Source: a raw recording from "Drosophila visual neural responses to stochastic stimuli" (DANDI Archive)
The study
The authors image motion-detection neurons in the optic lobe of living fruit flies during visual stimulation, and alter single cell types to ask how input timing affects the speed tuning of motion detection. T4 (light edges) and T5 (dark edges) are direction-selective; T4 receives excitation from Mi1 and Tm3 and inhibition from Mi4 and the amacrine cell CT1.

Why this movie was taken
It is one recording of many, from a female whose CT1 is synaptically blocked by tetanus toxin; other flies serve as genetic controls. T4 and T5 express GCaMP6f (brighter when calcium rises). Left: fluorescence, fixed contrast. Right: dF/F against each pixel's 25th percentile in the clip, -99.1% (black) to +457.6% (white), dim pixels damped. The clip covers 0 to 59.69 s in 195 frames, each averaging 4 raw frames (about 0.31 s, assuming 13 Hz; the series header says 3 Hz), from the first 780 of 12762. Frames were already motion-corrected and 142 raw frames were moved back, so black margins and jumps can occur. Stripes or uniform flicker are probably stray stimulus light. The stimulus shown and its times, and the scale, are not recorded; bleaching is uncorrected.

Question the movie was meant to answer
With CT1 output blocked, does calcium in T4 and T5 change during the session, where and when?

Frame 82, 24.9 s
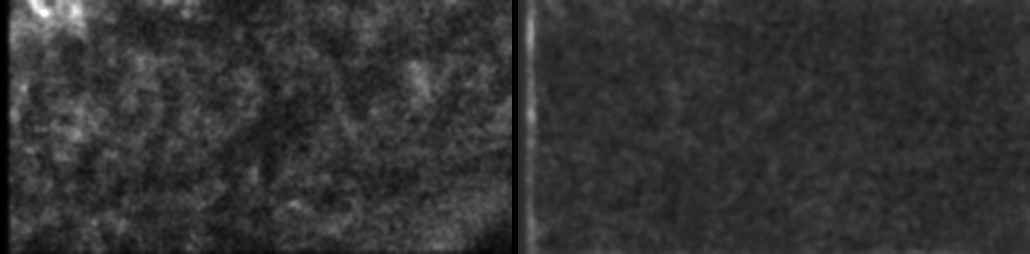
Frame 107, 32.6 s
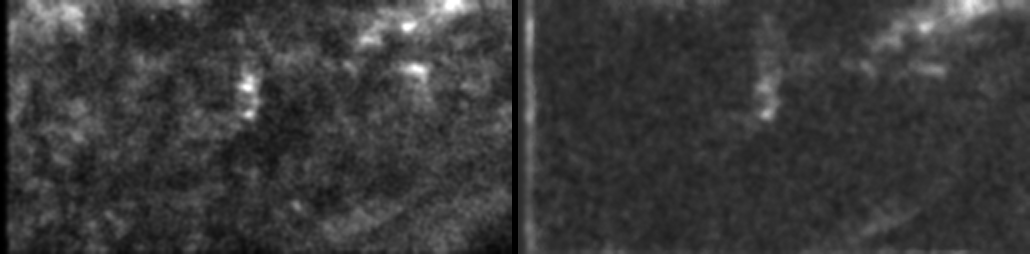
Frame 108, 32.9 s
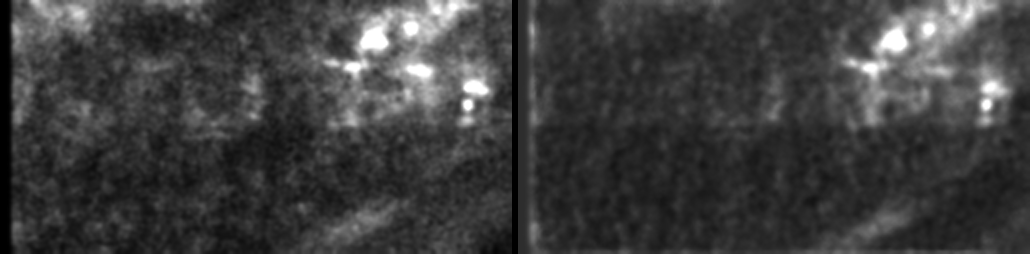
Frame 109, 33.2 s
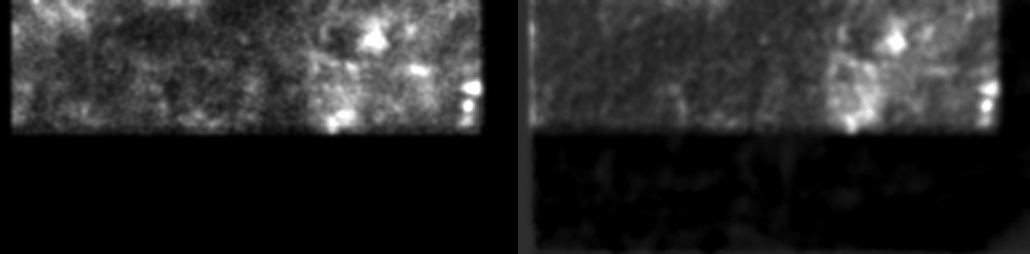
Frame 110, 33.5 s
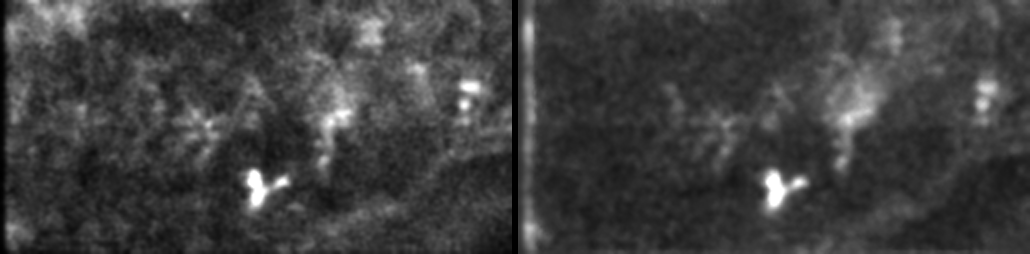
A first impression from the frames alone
The same three T4/T5 sites are recruited in opposite order in two bursts, and at different speeds. Near 21 s the order is core (20.6 to 20.9 s), central stack (20.9 to 21.2 s), then spots in the opposite cluster (21.2 to 21.5 s). Near 56 s it is reversed and slower: opposite cluster (54.5 to 56.0 s), stack (peak 56.3 s), core (57.2 to 57.8 s). In the 32 s episode the stack again precedes the strong core response and fades as the core ignites. Features crossing the retinotopic map in opposite directions would explain the reversal. A single T4 or T5 subtype should then strongly prefer one order. If the very same processes answer both, either different direction subtypes are intermingled within each site or direction tuning is weak, which would matter in a fly without CT1 inhibition. This is inference: the stimulus is unknown and only a few bursts are available.

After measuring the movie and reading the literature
Fly motion-cell sites swap activation order between bursts
In one fly, groups of motion-detecting processes that lit up early in one burst lit up late in another, but the exact three-spot reversal is not secure, only one pair of bursts was compared this way, and such swaps also occur in control flies.

What cannot be tested comes first: the stimulus is not stored, so neither its direction nor any cell's tuning can be measured, and only the first 780 of 12762 raw frames were supplied. The cause of the order is untested.

T4 and T5 cells map visual space and each prefers a direction. The reader saw three sites fire in one order near 21 s and the reverse near 56 s. At 56 s left, stack, core is secure in 99-100% of box choices. At 21 s the core is usually early, but core, stack, left appears in only 16-53% of choices depending on the timing measure. So the exact reversal holds securely in 1 of its 2 bursts, while the core's change from first to last stands.

A wider test counted against my first, chance reading. Across 14 separated sites, early sites at 21 s tend to be late at 56 s: half-rise rank correlations -0.71, -0.87 and -0.55 at three spacings. Peak times are weaker, with P<0.05 at 1 of 3. Sites within groups are not independent and I chose the test afterwards, so those P values are optimistic. The groups are not a clean sweep: a left-half arc belongs with the core, and a star left of the stack peaks last at 56 s. The 32 s burst, core then stack then core, fits neither order.

The core pixels are re-used as closely as within a burst (0.87), the stack mostly (0.76), the left site partly (0.59). One pixel can hold several cells, and subtypes cover overlapping visual space (PMC8769539), so re-use is not evidence of weak tuning.

Order reversal is not special to CT1 block. Burst pairs reversed in 10 of 27 cases across 3 of 3 control flies, and 1 of 18 across three CT1-block flies. That test missed the 56 s burst, P is uncorrected, and 7 of the 10 come from a heavily repositioned recording. Mixed lags were also commoner in controls, 92-98% against 73-91%; neither contrast is matched for event number, so I draw no genotype conclusion.

Data handling: averaging four raw frames gives 0.31 s steps, the size of the 21 s stack-left gap, so averaging could produce that order. It could not produce the 1-3 s gaps at 56 s. Repositioning damaged frames 108-110, in the 32 s burst, and the left site is near the moving image edge. A one-minute, single-plane excerpt limits the number of bursts.

Best reading (inferred): changing visual input recruits re-used groups in varying order, here once swapped. The paper itself could not be opened.

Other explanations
1. Features crossing the map in opposite directions, answered by mixed direction subtypes: about 40%, contained in the 75% above. For: sign of time against x flips between bursts at 3 of 3 spacings by half-rise. Against: the left-half arc follows the core group; the star left of the stack peaks last at 56 s; stimulus unknown.

2. Other change in visual drive (edge polarity, location, pattern): about 35%, contained in the 75%. For: two spatially mixed groups rather than a sweep. Untested.

3. Chance order among few bursts and selected sites: about 15%. For: post hoc choice, non-independent sites, 1 of 8 negative pairs in the automatic test of this movie. Against: a check.

4. Spontaneous or movement-related activity: about 5%. Not separable without the stimulus.

5. Weak direction tuning from CT1 block: about 3%. Against: reversals in 3 of 3 control flies, and pixels can hold several cells. In the pairwise test both-sign lags were 73-91% of pairs in CT1-block and 92-98% in control flies, opposite to what this predicts; event counts differ, so the contrast is not evidence about genotype.

6. Motion, registration or averaging artefact: about 2% for the order as a whole. See full report.

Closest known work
Nearest opened: PMC8769539 (passages). GCaMP6f in T4/T5 terminals, ON and OFF edges in eight directions, retinotopic order, six subtypes covering largely overlapping visual space. Same: indicator, cell types, spatially mixed tuning. Differs: known stimulus, no CT1 block mentioned in the passages read, no burst-order analysis. Left as new: only a swap of activation order in one burst pair of one CT1-block fly, with unknown cause.

PMC5047565 (passages): diagonal motion activates lobula plate regions overlapping those of cardinal directions. Same: shared regions answer several directions. Differs: controlled gratings, no order analysis, no CT1 block.

PMC8371135 (passages): CT1, Tm9 and Tm2 carry ON information to T5; nothing on activation order in what I read.

PMC13211874 (search abstract only): blocking C2/C3 affects direction selectivity. PMC5582866 (search abstract only): enhancement and suppression in all four T4/T5 subtypes.

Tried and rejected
Motion: shifts small in the bursts. Clean single sweep: rejected by arc and star timing. Different cells in each burst: not supported for the core or most of the stack, unresolved for the left site. My chance reading: weakened by a check. Stable lag: core-stack lag 0 at 9-33 s (r 0.58), stack leading by 1.54 s at 34-60 s (r 0.82), dominated by one burst. Pairwise sign test: lenient; clean synthetic fixed order 6-7%, random 59-91%, but fixed order with one-third spurious events 79%; main movie 39/45 against shuffled 95%, controls above shuffled. Automatic burst test missed the 56 s burst in this movie, so it is not a replication of a check.

